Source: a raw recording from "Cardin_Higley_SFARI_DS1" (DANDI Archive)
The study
MeCP2 regulates gene expression; its loss causes Rett syndrome and its excess MECP2 duplication syndrome. The authors imaged the neocortex of awake, head-fixed control, MeCP2 knock-down and MeCP2 overexpression mice to compare large-scale activity.

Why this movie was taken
It is one recording of many, not chosen for its content. Female mouse 406, CRISPR MeCP2 overexpression; no stimulus listed. Dorsal neocortex, both hemispheres from above. GCaMP (470 nm excitation) brightens with pooled neural activity; each pixel pools many cells. The authors corrected for blood flow. Left: fluorescence, fixed contrast, gamma 0.7. Right: dF/F against each pixel's clip mean, smoothed, -3.1% (black) to +4.5% (white), so grey levels are relative to this clip only. Midline and rear-vein changes are likely residual blood signal; mottling is noise. 200 frames, 0 to 59.7 s, about 0.3 s apart, each averaging 3 raw frames from late in the session; coarsely sampled and interpolated; no motion or bleaching correction by the preparers. Scale not recorded; orientation may be rotated or mirrored. Wheel speed (2 s means): running at about 0-6 s, near zero until about 52 s, then running again, slowing in the last 2 s. Face movement peaks at about 4-6 s, with a smaller rise near 36-40 s and higher values from about 52 s.

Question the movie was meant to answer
How does cortical fluorescence vary over space and time in this awake mouse, and does it vary with running or face movement?

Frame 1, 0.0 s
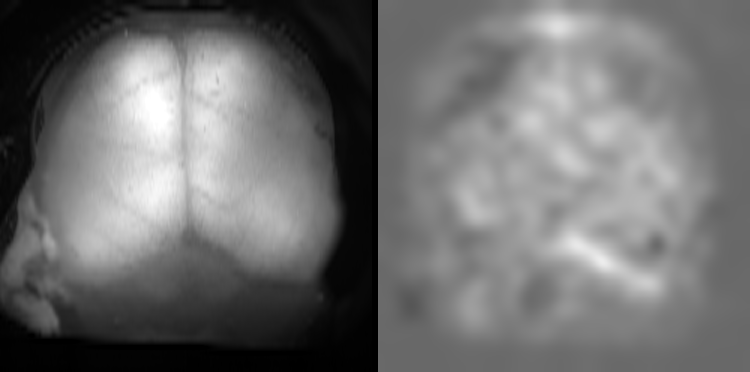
The dorsal neocortex of an awake mouse lies under the imaging window. Its two hemispheres meet at the midline sinus, and the dimmer tissue behind their diverging rear edges is probably midbrain or cerebellum. Frontal motor areas would then lie at the opposite end, with somatosensory cortex lateral and retrosplenial and visual cortex toward the rear. In these circuits, spiking and synaptic input raise calcium in cell bodies and neuropil, and GCaMP reports the pooled rise. Thalamic input, long-range and callosal connections tend to co-activate areas, often symmetrically, while cholinergic and noradrenergic arousal signals shift cortical state when mice run or move their faces. MeCP2 tunes gene expression in these neurons, so the experiment asks whether excess MeCP2 alters such large-scale activity; this one animal cannot settle that.

The mouse is running now, and cortex on both sides sits about 1 to 2% above its clip mean, with central areas slightly above frontal ones. That fits modest, diffuse activation during locomotion, although the fine patchiness is within the noise. The strongest signal, about 3%, follows the rear margin of one hemisphere, where a large vein runs, with another at the front midline. Both probably reflect residual blood signal rather than neuronal firing: in other mice the large veins draining to the midline sinus lose blood as locomotion starts (PMC11931294), and less blood absorbs less light. Uneven raw brightness reflects GCaMP expression and optics as well as activity.

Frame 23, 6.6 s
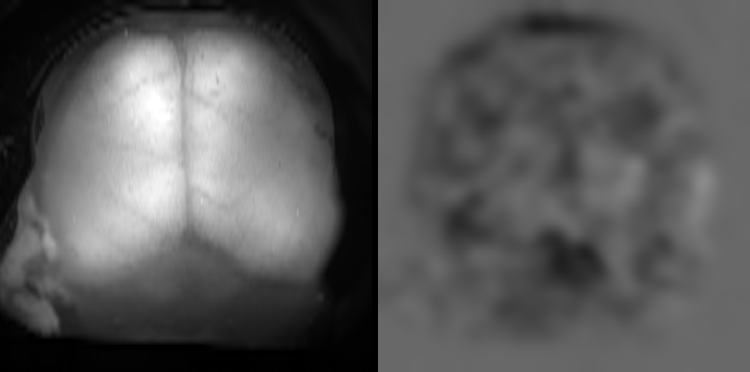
Both hemispheres brighten together while the mouse runs, then dim as it slows. GCaMP signal steps up by about 1% between 0.6 and 0.9 s and reaches about 3% by 1.2 s in matching areas on either side of the midline, and these central areas stay above the frontal cortex at 2.1 and 3.3 s. They probably include limb and trunk somatosensory cortex and adjoining motor cortex, where stepping feedback, motor commands and arousal input could converge, with callosal links helping to match the two sides.

The signal sags to about 1.5% at 2.7 s, near the fastest listed wheel speed, and peaks again near 2.8% at 3.6 s, so it does not simply track speed. It dips at 4.5 s, when frontal cortex reaches its mean but central areas stay slightly raised, partly recovers through 6.0 s, and is mostly at or below its clip mean by 6.6 s, as running ends. Loss of locomotor and arousal drive could explain the final drop, but the earlier dip falls within the peak of face movement. The midline sinus, rear veins and tissue behind the cortex swing too, so residual blood signal or another shared optical change probably contributes. The surface vessels barely shift sideways, so brain motion within the image plane explains little of these swings.

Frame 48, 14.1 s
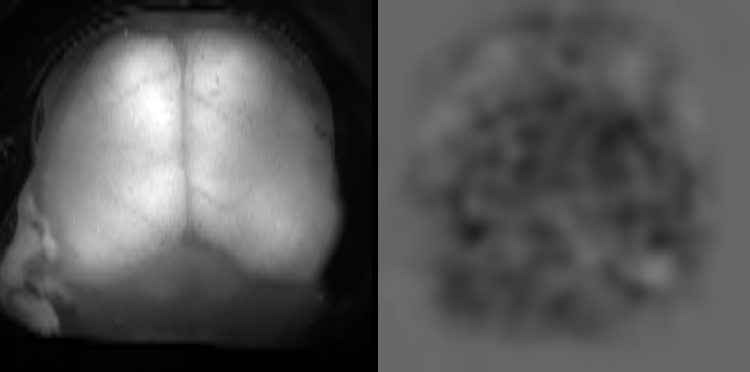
The cortex falls into a deeper, widespread trough just after the mouse stops running, then rebounds while it stays still. From 7.8 to 10.2 s GCaMP signal is low across both hemispheres, reaching about 2.5% below its clip mean, though frontal areas, probably motor cortex, stay relatively brighter on both sides, most clearly at 7.8 s. Fading locomotor and arousal drive could quiet central and posterior circuits more than frontal ones. However, the deepest dimming lies in the midline sinus and the rear venous junction, spreading into tissue behind the cortex, and these veins dim together with the cortex rather than seconds later. Large veins lose blood as mice start to run (PMC11931294), so their refilling after a stop could darken them, and incompletely corrected blood signal probably deepens the trough.

By 11.7 s much of the cortex is back above its clip mean, and after another brief dip and recovery its central areas are about 1.3% low again by 14.1 s. With the wheel near zero, running cannot explain this rebound and dip; spontaneous, shared changes in cortical state are possible, as are slow vascular fluctuations. The small bright rear patch at 12.9 and 14.1 s lacks a partner in the other hemisphere and lies near the vein, so it is weak evidence for local visual-area activity.

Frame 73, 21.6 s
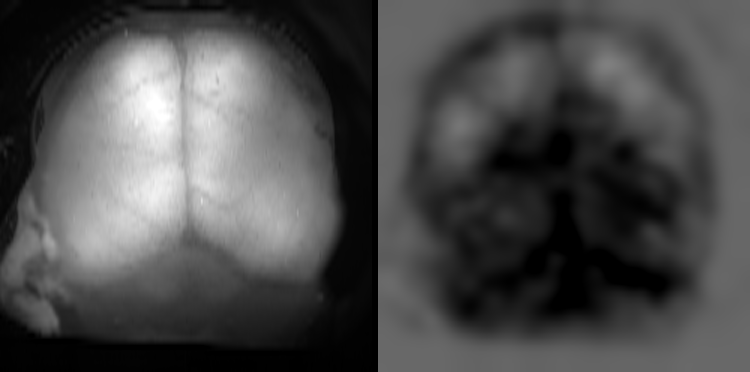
Central and posterior cortex rests about 1% below its clip mean for about five seconds, then falls abruptly while frontal cortex holds near its own mean. Frontal areas on both sides are very slightly raised at 18.0 s, little regional pattern remains at 19.5 s, and medial cortex, including the frontal midline, dims by 20.4 s. Between 21.0 and 21.6 s central and posterior cortex drops to about 2.5% below its mean, whereas frontal and anterolateral areas, probably motor and perhaps orofacial sensorimotor cortex, return to about their mean in both hemispheres. They are spared rather than clearly activated; shared thalamic or callosal input could hold their activity up while other circuits fall.

The deepest loss again traces the midline sinus and rear veins and includes tissue behind the cortex, and the brain's rim darkens on both sides. A sideways brain shift would brighten one edge and darken the other, so blood volume or a change of focus fits better, and the loss cannot be read simply as neuronal silencing. The mouse is still and face movement is low. A trough this deep without recent running weakens my earlier suggestion that fading locomotor drive caused the one near 8 to 10 s; both may reflect a spontaneous shift in state or vascular tone.

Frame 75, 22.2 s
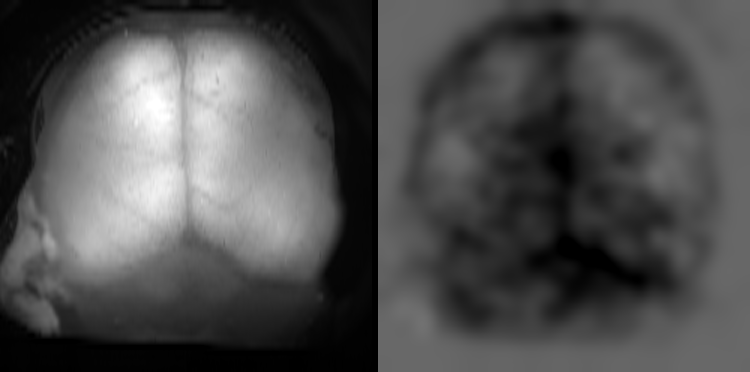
The frontal-posterior contrast halves within about 0.6 s, while the mouse is still. At 21.9 s central and posterior cortex regains about a quarter of its lost signal on both sides and then stays deeply dimmed, nearly 2% below its clip mean at 22.2 s. Frontal areas hold near their mean at 21.9 s, then dip by about 0.5% at 22.2 s, with faint anterolateral patches outlasting them. The small frontal fall is compatible with shared excitatory input weakening, as calcium clears and GCaMP dims over hundreds of milliseconds. Posterior circuits may be regaining a little synaptic drive, but tissue behind the cortex recovers by more than the cortex does, so a shared, non-neuronal signal could explain the partial rebound.

Residual blood signal remains plausible along the midline and rear veins, which darken again by 22.2 s. A change this small does not decide between blood and neurons, and it leaves most of the 21.6 s trough in place.

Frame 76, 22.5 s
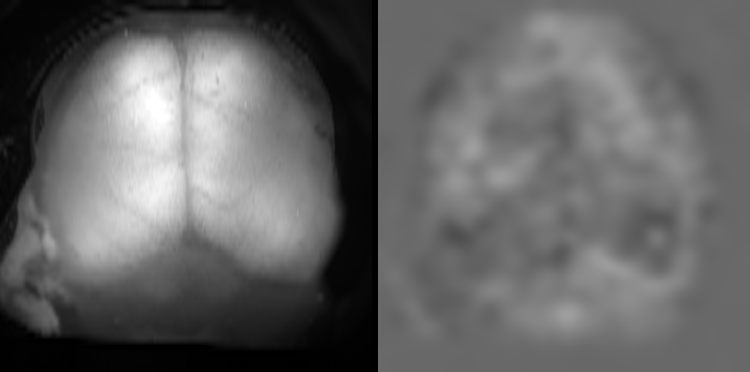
The cortex completes its recovery in a single 0.3 s step, with both hemispheres returning to their clip mean or slightly above while the mouse stays still. Central cortex gains about 2.4% and frontal cortex about 1.5%. Frontal and anterolateral areas, probably motor and somatosensory cortex, end modestly raised on both sides. Medial cortex sits near its mean, and a few posterolateral patches remain slightly low. The listed face movement rises modestly in this two-second period, so arousal carried by neuromodulatory or thalamic input could recruit both hemispheres, since GCaMP can brighten within about 100 ms, but the patches are too uneven to define areas.

The non-cortical structures argue against a purely neuronal rebound. The midline sinus loses its deep dimming, the rear vein of one hemisphere flips from among the darkest structures to brighter than its mean, and tissue behind the cortex gains as much as cortex. The surface vessels do not shift sideways with the step, so in-plane brain movement is unlikely. A slow blood-volume change alone is also unlikely to reverse so fast; a venous pressure pulse or a brief change of focus, mixed with some real neural recovery, remains possible.

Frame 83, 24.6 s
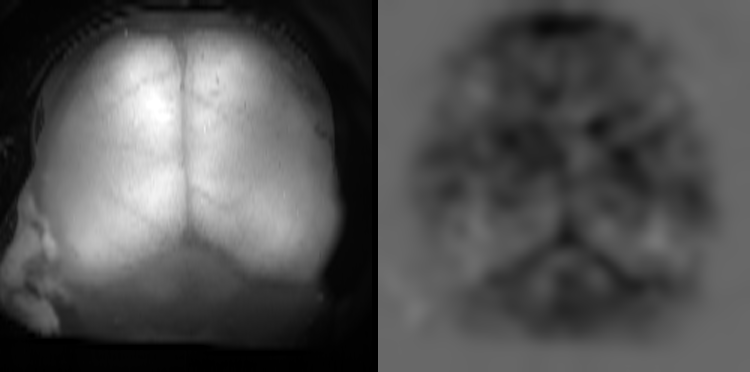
The cortex holds a mild, diffuse rise of about 1% for about a second, then both hemispheres lose signal together while the mouse stays still. From 22.8 to 23.4 s GCaMP signal sits slightly above its clip mean with no clear area pattern. By 24.0 s it has slipped below, and it deepens through 24.6 s, most strongly in matching central areas on either side of the midline, probably limb or trunk somatosensory and adjoining motor cortex, at about 1.7% below. Much of posterior cortex dims about half as much.

The listed face movement falls to its lowest two-second mean of the clip here, so withdrawal of shared neuromodulatory or thalamic drive could quiet these paired areas, and calcium clearance fits a decline over about a second. The midline between them stays slightly less dim, so spillover from the sinus is a poor explanation there, although local blood volume could contribute. The frontal midline, rear veins and tissue behind the cortex also darken, so a vascular component remains likely. Frontal cortex now falls too, unlike at 21.6 s, so the two troughs probably do not reflect the same cortical state.

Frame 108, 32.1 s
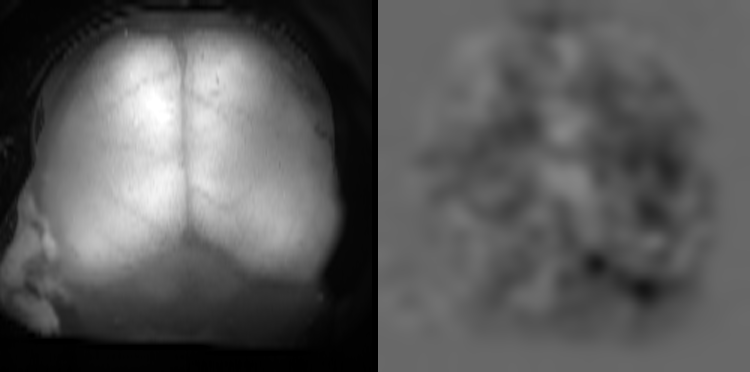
The cortex reaches its deepest trough of this rest period at 25.5 s, almost 3% below its clip mean, then recovers from front to back while the mouse stays still. The low point falls in the two seconds with the least listed face movement, so low arousal could contribute. By 25.8 s the loss runs from central cortex of one hemisphere obliquely to the midline. The brain's rim, rear veins and tissue behind the cortex darken too, so blood signal or a focus change probably deepens it; this weakens my 24.6 s argument for a mainly neuronal loss in paired areas.

About half of the signal is back by 27.0 s. At 27.6 to 28.2 s frontal areas, probably motor cortex, rise slightly above their mean on both sides while central cortex stays low, resembling the 21.6 s contrast. A brief dip at 30.0 s, deepest in the rear veins, interrupts this, and the slight frontal excess returns at 30.9 s. This suggests a recurring state lasting seconds, perhaps sustained by shared thalamic or callosal input. Slow vascular change remains possible.

By 32.1 s that pattern has broken up. Lateral cortex dims in one hemisphere, and the brighter midline patches overlie the sinus, making them weak evidence for retrosplenial activity.

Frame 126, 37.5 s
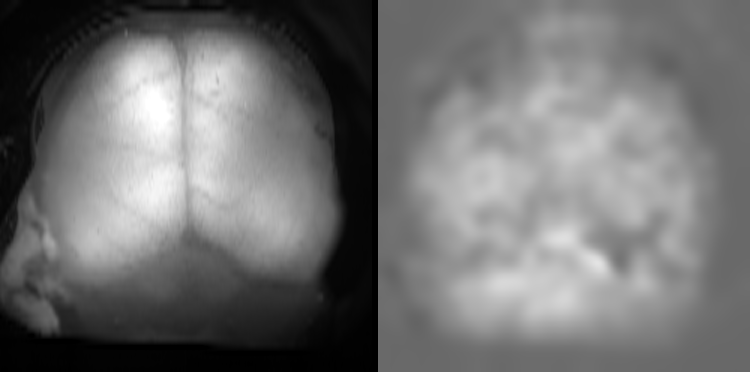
The cortex passes through two more troughs, then rises broadly in both hemispheres as face movement picks up, with the wheel still near zero. At 33.0 s paired central areas dim to about 2% below their mean, and by 33.9 s lateral cortex, probably somatosensory, stays relatively bright on both sides while posterior cortex is low. Signal returns to its mean or slightly above by 35.1 to 35.7 s. The frontal-posterior split reappears at 36.6 s, then central cortex jumps by about 2% within 0.3 s and widespread brightening follows by 37.5 s that spares the frontal margins.

Cholinergic or noradrenergic arousal accompanying facial movement could recruit both hemispheres this way without running. However, the 36.0 to 36.6 s trough also falls near the start of the face-movement rise, and tissue behind the cortex brightens as strongly as cortex at 37.5 s. The rear vein flips from dark to a bright edge beside a dark patch, but the local vessel pattern moves far too little to produce this by displacement, so a change in venous blood fits better. Because split and rise look roughly like opposites and the veins join both, a shared vascular signal may contribute to both, weakening my 32.1 s reading of a recurring neural state.

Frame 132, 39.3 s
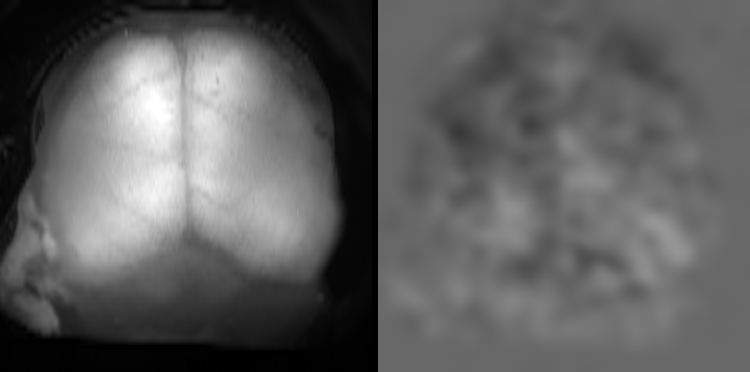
The cortex loses its broad activation within about two seconds, front first, while face movement is still in its modest rise. The mouse is not running, although the wheel turns very slightly backward in this period, so a small posture change is possible. GCaMP signal peaks across both hemispheres at 37.8 s, falls sharply at 38.1 s, rebounds at 38.4 s and then declines. Frontal and anterolateral areas, probably motor and orofacial sensorimotor cortex, sink below their mean on both sides by 39.0 s, more deeply in one hemisphere by 39.3 s. Patches of central and posterior cortex stay slightly raised, roughly the inverse of the 21.6 s split. Frontal circuits may be losing shared thalamic or callosal drive while arousal input sustains posterior ones.

The rear vein alternates bright, dark, bright and dark from 37.8 to 38.7 s, with cortex and tissue behind it following. The vessels' positions do not alternate with it, so vascular pulsation, perhaps from undersampled breathing, fits better than brain movement, and the rapid swings are poor evidence for neural bursts. The slower frontal decline is a better neural candidate, though vascular change could contribute. My 37.5 s link between broad brightening and facial arousal now looks weaker.

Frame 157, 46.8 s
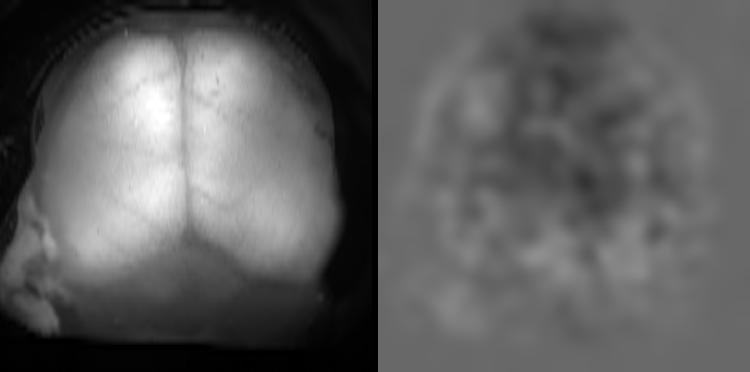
The resting cortex keeps fluctuating without running, and its signal briefly separates from that of the surrounding tissue. After the frontal dip, both hemispheres return to their mean or slightly above by 39.6 to 40.5 s, and central areas, probably limb and trunk sensorimotor cortex, are raised by about 1% at 41.1 to 41.7 s. From 42.3 to 42.9 s central and posterior cortex sits about 1% low. By 43.2 s it has only partly returned, while the rear vein is almost 2% bright and tissue behind the cortex is raised. A signal moving everything the same way cannot explain that, so reduced shared thalamic or neuromodulatory drive is more credible here than in earlier troughs, although a focus change remains possible.

A broad rise then fills both hemispheres from 45.3 to 45.9 s, reaching about 1.6% centrally and 1.8% posteriorly, with no running and little listed face movement. The veins rise more, so it is not clearly neuronal, and it collapses by about 1.5% within 0.3 s. By 46.8 s medial frontal and central areas are slightly low while posterior cortex, probably visual and retrosplenial, sits near its mean. Frontal midline vessels probably contribute to this dip. These swings do not need running or facial arousal.

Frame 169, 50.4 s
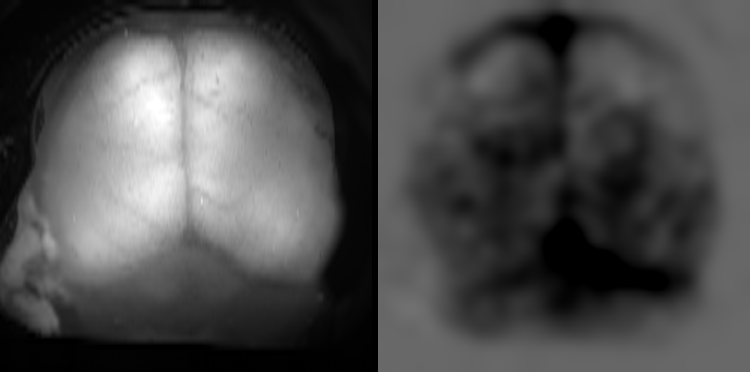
The cortex fluctuates for about two seconds, then sinks into a deep trough centred on its large veins, shortly before the listed return to running. Medial areas recover by 47.4 s, dip to about 1.5% low at 48.0 s and return near their mean at 48.6 s. A small dark focus marks the rear venous junction during that dip, clears by 48.6 s and returns at 49.2 s. It then deepens steadily to 50.1 s, with the front midline, while much of the cortex partly recovers. By 50.4 s the loss fills the sinus, frontal rim and rear vein, and central and posterior cortex drops by over 1% in 0.3 s, with tissue behind it. Paired frontal areas, probably motor cortex, dim least but stay below their mean.

A vein that darkens while cortex recovers suits venous filling, so blood signal deserves more weight here. The mouse could be tensing its body before it runs, but similar vessel-centred troughs at 21.6, 25.5 and 33.3 s were not followed by running, so this one need not be preparation. The broad final drop is poor evidence for neuronal silencing.

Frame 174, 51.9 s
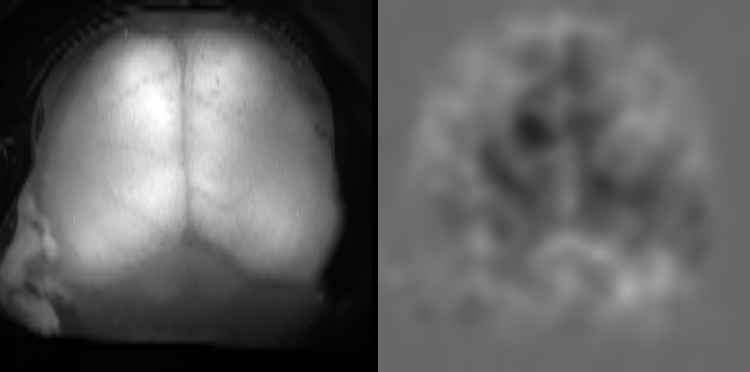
The large veins clear and the cortex recovers from its edges inward, just as running is about to resume. The rear venous dimming is still deep at 50.7 s, shrinks through 51.3 s, is gone by 51.6 s and reverses to a bright margin by 51.9 s. Venous drainage after engorgement could do this, and the bright margin is weak evidence for visual-area activity.

Anterolateral and lateral frontal cortex, probably orofacial and forelimb sensorimotor areas, reaches its mean at 51.0 s while posterior cortex is still about 2% low, and is modestly raised on both sides by 51.6 to 51.9 s. Listed face movement has begun to rise, and in other mice cortical activity ramps up widely before voluntary running (PMC10120783), so arousal or motor preparation could recruit these areas. Medial frontal cortex lags and is still slightly low at the end.

By 51.9 s lateral cortex is mostly slightly raised, while central areas stay low on both sides, with the deepest focus in one hemisphere's medial cortex. The sinus between them has recovered, so reduced local synaptic drive is plausible there, although local blood volume could also lag.

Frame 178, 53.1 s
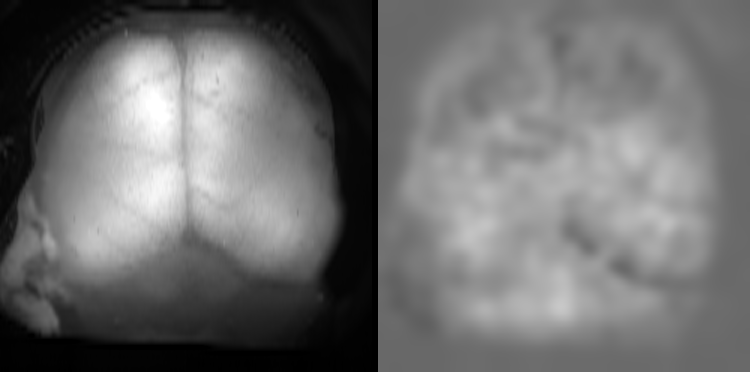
Both hemispheres brighten abruptly about a second after the listed return to running, which also brings more face movement. The paired central dimming has largely lifted by 52.2 s, and cortex then stays near its mean through 52.8 s. By 53.1 s GCaMP signal has jumped by almost 2% across central and posterior cortex on both sides, probably somatosensory, visual and retrosplenial areas, while frontal areas, probably motor cortex, were already slightly raised and barely change. Stepping feedback and cholinergic or noradrenergic arousal could recruit these circuits together, and central areas also exceeded frontal ones during the first run. Because wheel speed is averaged over 2 s, and averages only about 3 cm/s here, the delay from movement onset is uncertain.

The rise is not clearly neuronal, however. Tissue behind the cortex brightens almost as much, and one hemisphere's rear vein turns from a bright margin at 52.2 s to a dark line. The vessels shift too little sideways to produce that, so changing venous blood is the likelier cause. The similar rise at 37.5 s came without running, so a change of this size is not specific to locomotion.

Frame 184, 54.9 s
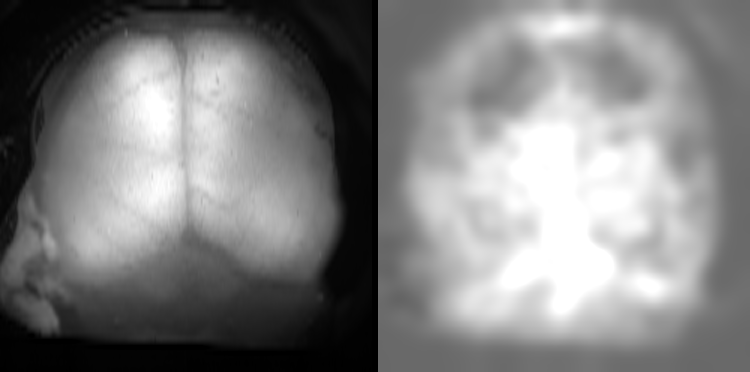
As the mouse runs, central cortex activates in both hemispheres, beyond any level it reached at rest, while paired frontal areas, probably motor cortex, rise much less. GCaMP signal surges to about 4% across central and posterior cortex at 53.4 to 53.7 s, with frontal areas at 1.0 to 1.4%, then falls by 54.0 s. At 54.3 s a central band, probably limb and trunk somatosensory cortex, stays near 3% on both sides while posterior cortex and the veins fade and frontal areas return almost to their mean. That band is the better neural candidate, since stepping feedback and arousal input could sustain it. In other mice, too, activity rises widely as voluntary walking starts, and somatosensory areas lead during steady walking (PMC10120783).

The second surge is different: from 54.6 s the midline sinus brightens most, and by 54.9 s the signal fills the sinus and rear venous junction up to the display limit, with the frontal midline and tissue behind the cortex also bright. This roughly inverts the 50.4 s trough. Large veins lose blood at locomotion onset (PMC11931294), so venous emptying or overcorrected blood signal probably dominates. The frontal-posterior split at 21.6 s may likewise be partly one pole of this non-neuronal pattern.

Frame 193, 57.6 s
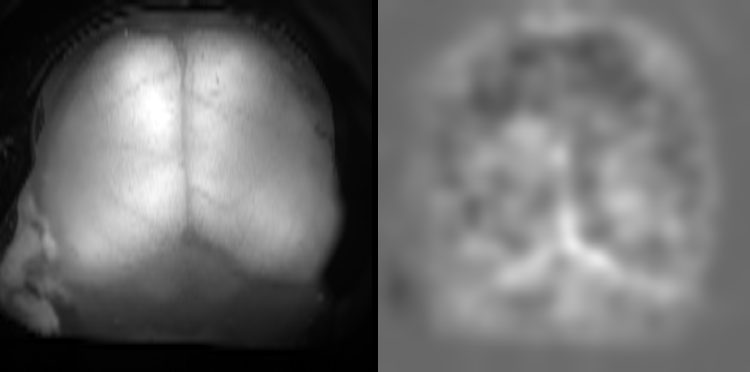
Central and posterior cortex lose their running-onset surge over about three seconds, although the wheel is now near its fastest of this run. GCaMP signal drains first from the midline sinus and medial cortex, leaving raised patches on both sides of central cortex, probably limb and trunk somatosensory areas, near 3% at 57.0 s. By 57.6 s these are uneven and about 1.5% above their mean. Onset arousal or sensory drive may be adapting; in other mice, too, activation shrinks once steady walking is reached (PMC10120783). The surge does not simply track speed.

The decline is not smooth: veins, posterior cortex and tissue behind it brighten together at 56.4 and 57.0 s and dim between, suggesting vascular pulsation or another shared signal. The rear veins are still about 3% bright at 57.6 s, so residual blood signal outlasts much of the cortical rise.

Paired frontal areas, probably motor cortex, fall from about 1% above their mean to about their mean. Reduced local drive is possible, but in other mice frontal neurons fire more during running, while blood volume rises in limb somatosensory cortex and not in frontal cortex (PMC6893036). Uneven blood correction could therefore mimic the frontal-central contrast.

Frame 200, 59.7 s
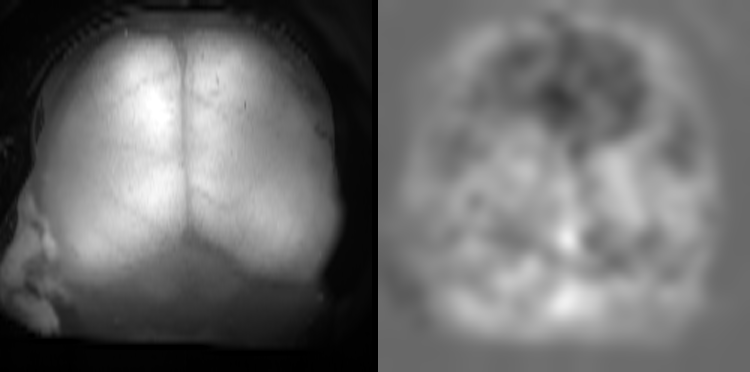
Central and posterior cortex flares once more as the mouse slows, but the large veins dominate the event. Cortex first sinks close to its mean by 58.2 s, with frontal areas below theirs. Tissue behind it and the rear venous junction lead the rebound at 58.8 s, then the junction reaches the top of the range at 59.1 to 59.4 s while paired central areas rise to about 3%. By 59.7 s central cortex has lost about 40% of that within 0.3 s. Vessels barely shift sideways, so uncorrected blood signal or a focus change explains the shared collapse better than in-plane movement or a neuronal burst. Its return during slowing also weakens my 57.6 s idea of adapting onset drive, although face movement stays relatively high.

Frontal areas, probably motor cortex, are about 0.6% low at 58.2 s with the veins little changed from their means, rise to about 1% during the surge, then fall to just below their mean on both sides, lowest near the midline. Reduced local drive is possible, but the fall is shared with the rest of the brain. Both runs brought a raised central cortex and a smaller frontal rise, yet swings at rest and the vein signal leave a neural link to running unproven.

